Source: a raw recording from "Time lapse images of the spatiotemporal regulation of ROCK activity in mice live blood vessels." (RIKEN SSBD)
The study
Subcutaneous arterioles of living mice were imaged by two-photon microscopy before and after focal laser ablation, used as a model of vasospasm. Mice carried FRET biosensors for ROCK, ERK or PKA, or a smooth-muscle calcium sensor; some received fasudil, hexamethonium, atropine or PBS.

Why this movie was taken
It is one of several atropine recordings, alongside control and other drug groups; the file name suggests a measurement of duration. Atropine blocks muscarinic receptors; it was presumably given beforehand, dose unknown. Grey is tissue fluorescence, the sum of two near-identical emission channels, probably a widely expressed FRET biosensor (label not recorded). It shows structure, not enzyme activity. Single panel, one optical plane, 186 x 74 µm, 0.290 µm/pixel; 107 frames, 1.26 s apart, 0 to 134 s. Frames 1-25 are baseline; 26-32 are black, with no images. Ablation is inferred to fall in this pause; imaging resumes at frame 33 (40 s). The saved target, presumably the ablation site, is 42% across and 66% down. Frames are means of two raw frames, smoothed, with fixed contrast and no motion or focus correction, so focus or stage shifts can mimic change. Oblique streaks in the lumen are probably moving blood cells.

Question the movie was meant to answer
With muscarinic receptors blocked, does the arteriole's shape or width change after focal laser ablation, and if so where and for how long?

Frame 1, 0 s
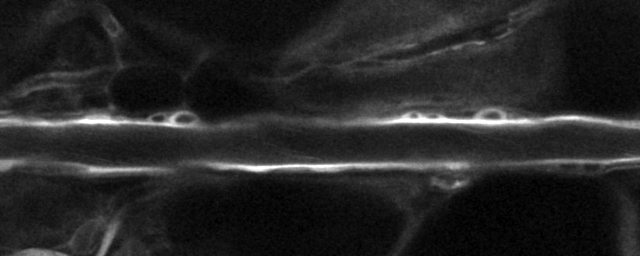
This is a small subcutaneous arteriole running between fat cells, the large dark rounded spaces bordered by thin fluorescent rims. An endothelial lining faces the blood, and smooth muscle wraps around it. In arterioles generally, calcium drives myosin light-chain phosphorylation and contraction, while ROCK sustains it by inhibiting myosin phosphatase. Nerves and endothelial signals such as nitric oxide adjust that tone. Acetylcholine can dilate through endothelial muscarinic receptors or contract muscle directly, so atropine, presumably already on board, tests whether either route shapes the response to injury.

Before injury the vessel is open, with nearly parallel walls about 13 µm apart and no local constriction. Faint oblique streaks in the lumen probably come from passing blood cells, suggesting flow. Both walls hold bright cytoplasm, but unevenly: part of the upper wall is dim, perhaps because it lies slightly out of the plane or expresses less sensor. The bright rings with dark centres on the upper wall's outer face are probably mural or perivascular cells whose nuclei exclude the sensor. The presumed target lies on the well-labelled lower wall, near the middle of the segment. Resting tone cannot be judged from one frame, but this width is the reference for any later narrowing.

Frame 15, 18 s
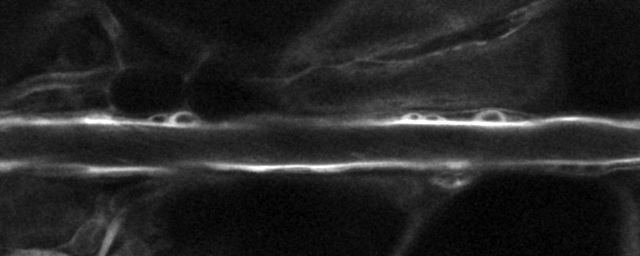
The arteriole holds a steady calibre through these 18 s of baseline. The walls stay about 13 µm apart along the segment, and the small bends of the upper wall come and go between frames, as breathing or slight tissue movement would cause. No segment progressively narrows or widens, so smooth-muscle force and blood pressure are probably close to balance, without obvious slow vasomotion. This does not show what atropine does to resting tone, because there is no pre-drug reference.

Blood is probably still flowing, because the faint lumen streaks appear in different places from frame to frame, as passing cells would. Most streaks lean the same way at a shallow angle, which suggests brisk flow in one constant direction, although the scan timing needed to turn that slant into a speed is not recorded. The perivascular cells keep their places on the wall. A thin fibre over the upper wall and the cell beneath the lower wall change in sharpness, more likely from a small focus shift than from remodelling. Sustained narrowing beyond this jitter would therefore stand out after injury.

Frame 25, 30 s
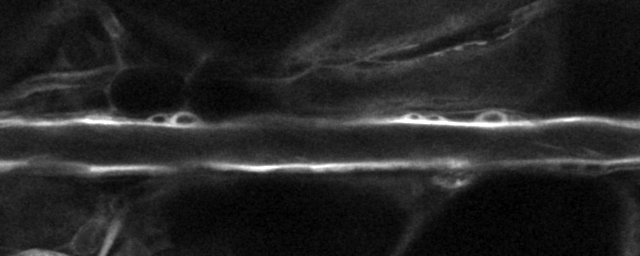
The arteriole does not visibly change over these last 12 s of baseline. Its walls stay about 13 µm apart, and the lower wall at the presumed target is still continuous and straight. Smooth-muscle force and blood pressure therefore probably remain near balance for the full 30 s, although a vasomotion cycle slower than that would be missed. Slight wall shifts between frames reverse and are no larger than the earlier jitter.

Streaks come and go in the lumen, most clearly toward the right end in this last frame, so blood cells are probably still passing through. The perivascular cells keep their shape and position, and the surrounding fat cells show no sign of being pulled or displaced.

This is the last image before the pause in which ablation is inferred. The fastest part of any response, in the roughly 10 s before imaging resumes, will go unseen, so the first frame afterward may already show a developed change.

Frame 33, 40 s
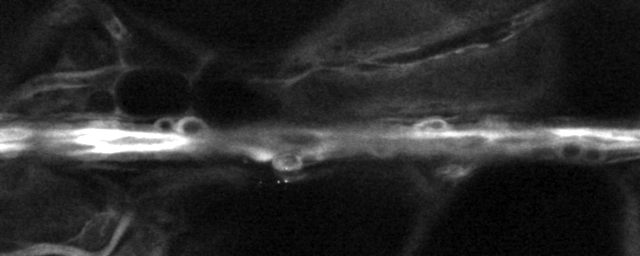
The arteriole has constricted strongly along the whole visible segment, not only at the injury. The walls, about 13 µm apart before the pause, now nearly meet; toward the left only a slit of lumen, about 1-2 µm high, remains. Most fat-cell borders stay nearly in place while both walls move inward, the lower one further, so a focus shift alone is unlikely, although different perivascular cells on the far segment show that the plane has moved somewhat. The outer margin has shrunk too, and the thicker, brighter walls fit smooth muscle shortening and crowding its cytoplasm, although passive collapse from lost pressure could add to this.

At the presumed target, the straight lower wall is broken by a rounded, bright-rimmed bulge about 8 µm across, with bright specks beside it, supporting local ablation damage there. It is probably an outpouching of the weakened wall, because in other vessels of this study a similar hollow opens onto the lumen, but a swollen cell is possible. Injury probably raised calcium in the muscle, with spread through gap junctions, nerves or released mediators; none is measured here. If atropine was effective, muscarinic signalling was not required for this narrowing. Lumen streaks are no longer evident, so flow has probably fallen sharply.

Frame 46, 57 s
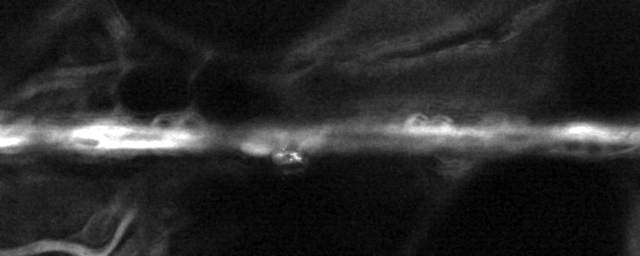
The arteriole stays tightly constricted for these 17 s, with no sign of reopening: the slit of lumen toward the left remains narrow, and no open channel returns on either side of the injury. Smooth muscle is probably holding its shortened state, which ROCK could support, though ROCK activity is not shown and low pressure could also keep the vessel shut.

The new event is at the injury. The dark pocket of lumen beside the bulge shrinks by 43 s and is filled with patchy fluorescent material by 46-48 s, which then changes little until 54 s. Because neighbouring fibres stay sharp while it fills, this is probably real. Platelets or other blood cells carrying the sensor may be plugging the site, or the contracting wall may have closed the last gap; the images cannot separate these.

By 57 s surrounding tissue blurs and jumps by about 1 µm, so the bright specks now seen in the bulge probably reflect a shift of plane rather than new damage.

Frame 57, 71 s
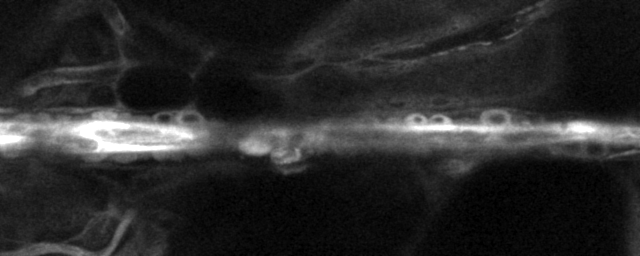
The arteriole stays constricted, with no open channel returning through the injured middle. Sharper focus from 58 s brings out rounded bulges along both outer margins of the left segment. These are probably circumferential smooth muscle cells cut across their width, swelling as they shorten, which favours active contraction over passive collapse alone. The brighter inner band is then probably mostly compressed endothelium. The earlier "slit of lumen" may therefore be partly or wholly sensor-excluding endothelial nuclei, since its grey ovals keep similar shapes.

Between 58 and 71 s the two edges of this inner band separate gradually, from about 4 to 5.5 µm, while nearby fibres stay about equally sharp. The far segment hardly changes. This could be the first slight relaxation, but a small change of plane could produce it too. The bulge at the injury holds its form, while the patchy material beside it dims slightly; the bright specks largely fade as focus recovers, as expected if they were not new damage. Persistent narrowing despite presumed atropine suggests that muscarinic input is not needed to maintain it.

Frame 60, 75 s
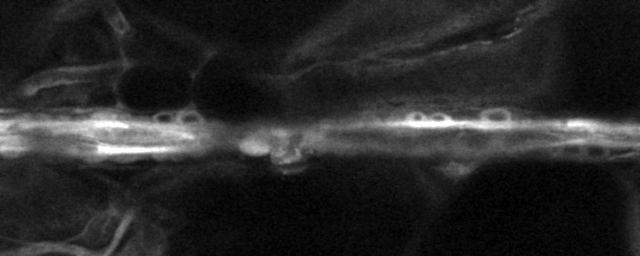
The arteriole starts to reopen, most clearly beyond the injury. Almost nothing moves until 73 s. Then, within one frame, the two walls of the far segment separate from about 4 to 6.5 µm, its outer margin widens by roughly 1 µm, and a darker channel with fine oblique lines appears between them. This probably means that its muscle coat is already yielding to pressure. The lines could be cells entering or lining folds.

On the left, the compressed endothelial band changes at the same moment: the bright, curved cytoplasm joining its two edges disappears, and the edges lie roughly 1 µm farther apart with a dimmer strip between them. The outer muscle bulges there barely move, so the smooth muscle on this side has not clearly relengthened, and blood pressure may be pushing the folded lining apart. The neighbouring tissue moves by well under 1 µm, so a shift of plane could contribute but is unlikely to explain the far segment's step.

The bulge and patchy material remain at the injury, with no channel visible through them, so flow is not shown to have returned. Only continued widening would confirm recovery.

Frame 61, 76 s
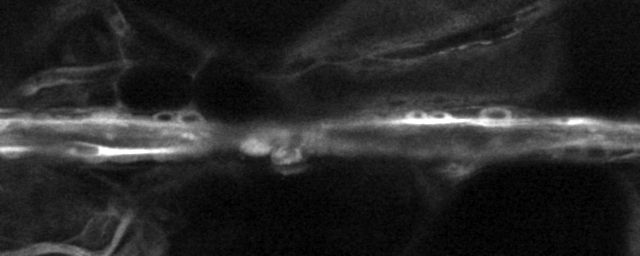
The arteriole keeps opening on both sides of the injury, strengthening the case for early recovery. On the left, within this one frame, the two edges of the lining move outward, the upper one more, adding roughly 1-1.5 µm between them, and a darker, lumen-like strip now runs along the lower lining. The outer muscle bulges there and nearby fat-cell borders hold their places, so this side's muscle coat has not clearly widened. Returning blood pressure is probably pushing the compressed endothelium back against the muscle, perhaps as muscle force begins to ease.

The far segment also gains about 1 µm, reaching roughly 7 µm, and there the outer margin moves with the lining, as expected if its muscle is already lengthening. The two sides may therefore be yielding in slightly different ways.

On the left, an oval set in bright cytoplasm now lies flat along the lower lining, probably an endothelial nucleus, which supports the earlier reading of the grey ovals. The faint speck between the edges could be a blood cell or a lining fold.

No continuous channel crosses the injury. The fibre above the vessel sharpens too, so a small plane shift may contribute.

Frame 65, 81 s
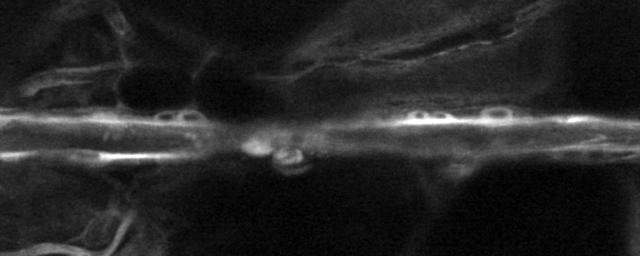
The arteriole's muscle coat now appears to be yielding on the left side of the injury as well, so reopening there is no longer confined to the lining. From 76 to 80 s the left lining's width barely changes. By 81 s both its edges have moved outward, each by about 0.5-1 µm, leaving roughly 10 µm between them, against 13 µm at baseline. The lower wall's outer margin moves too and its muscle bulges flatten, as expected if smooth muscle lengthens and thins under returning pressure. The nearby perivascular cells also flatten. Neighbouring fat-cell borders hold their places, making a plane shift less likely as the full explanation.

Much of the far segment has also continued to open, to about 8-9 µm over these 5 s, so relaxation is no longer one-sided.

Short oblique streaks appear in the wider, darker left lumen, so blood cells are probably moving there again. The injured middle still shows no continuous channel, so flow through it is unproven. Muscle force is probably falling in steps against pressure, while the damaged site lags. Without untreated controls here, this timing cannot be credited to atropine.

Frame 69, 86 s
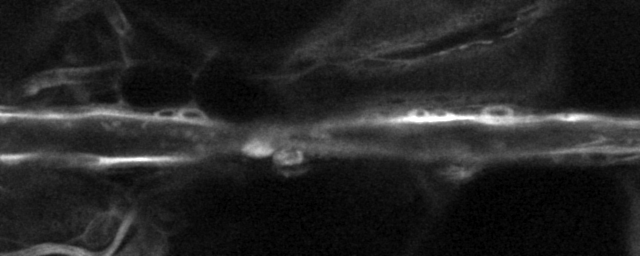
The arteriole's left segment regains nearly its resting calibre and the far segment follows, while the injured middle stays narrow, so a general constriction is becoming a local one. The left lining widens by about 1 µm at 82 s, holds near 11-11.5 µm until 85 s, then reaches roughly 12-13 µm by 86 s, partly because the upper wall bows outward. That wall's thick muscle layer thins as it moves and the fat-cell borders stay put, as expected if smooth muscle relengthens under pressure. This stepwise yielding probably means that muscle force is falling as calcium or myosin phosphorylation declines, though neither is shown.

Short rods and specks occupy new places in the left lumen in each frame, so blood cells are probably moving there, but they need not be passing the injury.

Well beyond the injury, the vessel widens by a further 1.5 µm or so, to about 9-10 µm, with a darker lumen by 86 s. Closer in, its walls taper toward the damaged site, where the hazy material is dimming but no clear channel appears. Local damage, persistent contraction or a plug could each hold this site closed.

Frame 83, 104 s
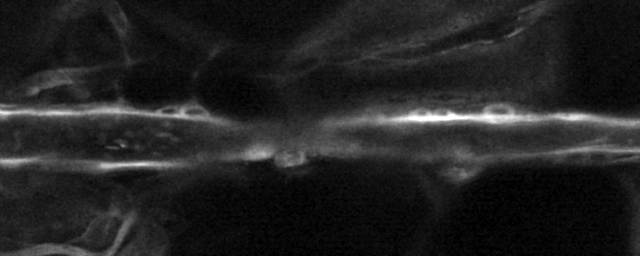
The arteriole's left segment relaxes past its resting width while the injured middle stays pinched, so the lasting constriction is now local. The left walls spread from about 12-13 µm to 13-14 µm by 92 s, then more slowly to about 14-15.5 µm by 104 s. Low muscle force probably lets pressure stretch this segment. If it lies upstream, resistance at the injury would raise its pressure; nitric oxide or other dilators could also contribute.

The far segment gains little more but is no longer strongly narrowed: about 70 µm past the injury it is near 11 µm wide, close to rest, whereas within 20 µm of the injury it is still only about 7 µm.

The left lumen now holds separate rounded bodies about 3 µm across, clustered at 95 s and arranged differently in later frames. Such clear outlines suggest blood cells or small platelet clumps drifting slowly rather than streaming, as expected behind a partial block. Through-flow remains unproven: both walls taper into a thinning haze at the injury, and no clear channel crosses it.

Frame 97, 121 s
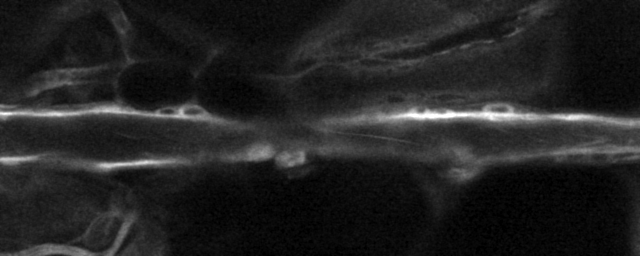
Blood flow is probably speeding up through the arteriole, although the injured middle remains its narrowest point. Small bodies still drift or turn over in the left lumen until about 116 s, but from 117 s they give way to oblique streaks. A raster scan draws a fast-moving cell out in this way, and a shallower streak generally means faster movement along the vessel. The streaks lean the same way as before injury, so flow probably keeps its original direction; in the usual raster order this would run from the left segment through the injury. Most are steeper than the baseline streaks, so left-side flow is probably still slower than at rest.

At 121 s one very shallow streak, about 25 µm long, starts just beyond the injury and runs down the far segment, the strongest sign yet of blood passing the damaged site. A side branch outside this plane could also supply it.

The left segment stays dilated at about 15-16 µm, and the pinch changes little in width while its haze keeps thinning. A small opening, perhaps above or below this plane, or a loosened plug could restore flow without obvious widening. The site therefore looks narrowed but probably not sealed, which weakens the earlier suggestion of a persistent plug. The bulge keeps its form, so local narrowing from damage or residual contraction outlasts the general spasm.

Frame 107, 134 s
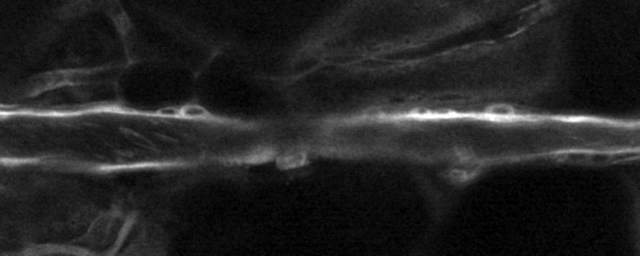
The arteriole has settled into a new state by the end of the recording: the left segment stays dilated at about 15-16 µm, the far segment is back to about 10-12 µm well away from the injury, and the injured middle remains the narrowest and haziest part. None of these changes beyond jitter, so muscle force is probably low on the left, while damage, residual contraction or both hold the wound site.

Blood movement looks uneven. Short, separate bodies reappear in the left lumen at 125 and 131 s, with longer oblique streaks at 129 and 134 s, mostly steeper than those before injury. The speeding up suggested at 121 s was therefore not sustained; flow probably fluctuates behind a partial resistance. The long streak beyond the injury does not recur, so passage through the site remains plausible but unproven.

With muscarinic receptors presumably blocked, the vessel still narrowed broadly by 40 s; its left side regained resting width by about 87-90 s, then overshot, and much of the far side nearly recovered. The local narrowing outlasts the movie, so its full duration is unknown, and atropine's effect cannot be judged from this vessel alone.

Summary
An arteriole's calibre reflects smooth-muscle force working against blood pressure, with nerves and endothelium adjusting the force. From 0 to 30 s this vessel held about 13 µm, with probable flow. By 40 s, after the inferred ablation, the whole visible segment had constricted until its walls nearly met, and a rounded bulge, probably an outpouching of the weakened wall, stood at the target. The shrunken outer margin and the rounded muscle profiles at 58-71 s favour active contraction, though lost pressure may have helped.

Clear reopening began on both sides at 75 s. On the left, the lining separated first and the muscle coat yielded from about 81 s; resting width returned by about 87-90 s, then rose to 15-16 µm. About 70 µm beyond the injury, width went from 4 µm to about 11 µm by 92 s and nearly 12 µm by the end; at the far edge it stopped near 10 µm. The injured middle lagged most: just past the target it reached only 7-8 µm, although its haze thinned by more than half. Lumen streaks suggest flow returned unevenly, probably slower than at rest. ROCK activity and calcium are not shown.

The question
Partly answered. The arteriole does change shape and width: it narrows along all visible 186 µm by 40 s. On the left, narrowing lasts until about 87-90 s, or roughly 47-60 s given the unseen onset, then becomes mild dilation. The far segment is mostly recovered by about 92 s but does not overshoot. Narrowing at the injury and in the 30 µm or so past it lasts through 134 s, at least 94 s, so its full duration is unknown. The key frames are 0, 40, 75, 86 and 134 s.

If atropine was effective, muscarinic signalling was not required for the constriction or for recovery. Two drug-free recordings of the study also constrict after ablation, one to near closure with partial reopening within about 2 min and one by about half, and two other atropine vessels range from full recovery to lasting narrowing at and beyond the injury. With such spread, any change in strength or duration needs the whole group. A single uncorrected plane also limits width measurements, especially in the hazy middle.

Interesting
1. Constriction reached both field edges, about 80 and 110 µm from the target, within about 10 s. Muscle or endothelial coupling, nerves, released mediators or a pressure drop could explain this. In rat mesenteric arteries, constriction can spread through muscle gap junctions at about 2.5-3 mm/s [PMC6169741], far faster than needed here. The spread is clear; its cause is not. Fast calcium imaging through the ablation, with gap-junction or nerve block, would test it.

2. Recovery was asymmetric: the left overshot, while the far side approached but did not exceed resting width. Higher pressure upstream of a partial block, or uneven dilator release, could cause this. Streaks lean the same way before and after injury and, in the usual raster order, would place the left upstream; the scan order is not recorded. I am fairly confident of the asymmetry, less so of the cause. Labelled plasma, line scans and nitric oxide synthase inhibition would help.

3. On the left the lining separated at 75-76 s, before the muscle coat clearly yielded at about 81 s, whereas in the far segment lining and outer margin widened together from 75 s. Returning pressure may unfold compressed endothelium first where muscle is still shortened, then stretch relaxing muscle in steps. My confidence in this order is low to moderate, because plane shifts could contribute. Fast volume imaging with separate endothelial and muscle labels would test it.

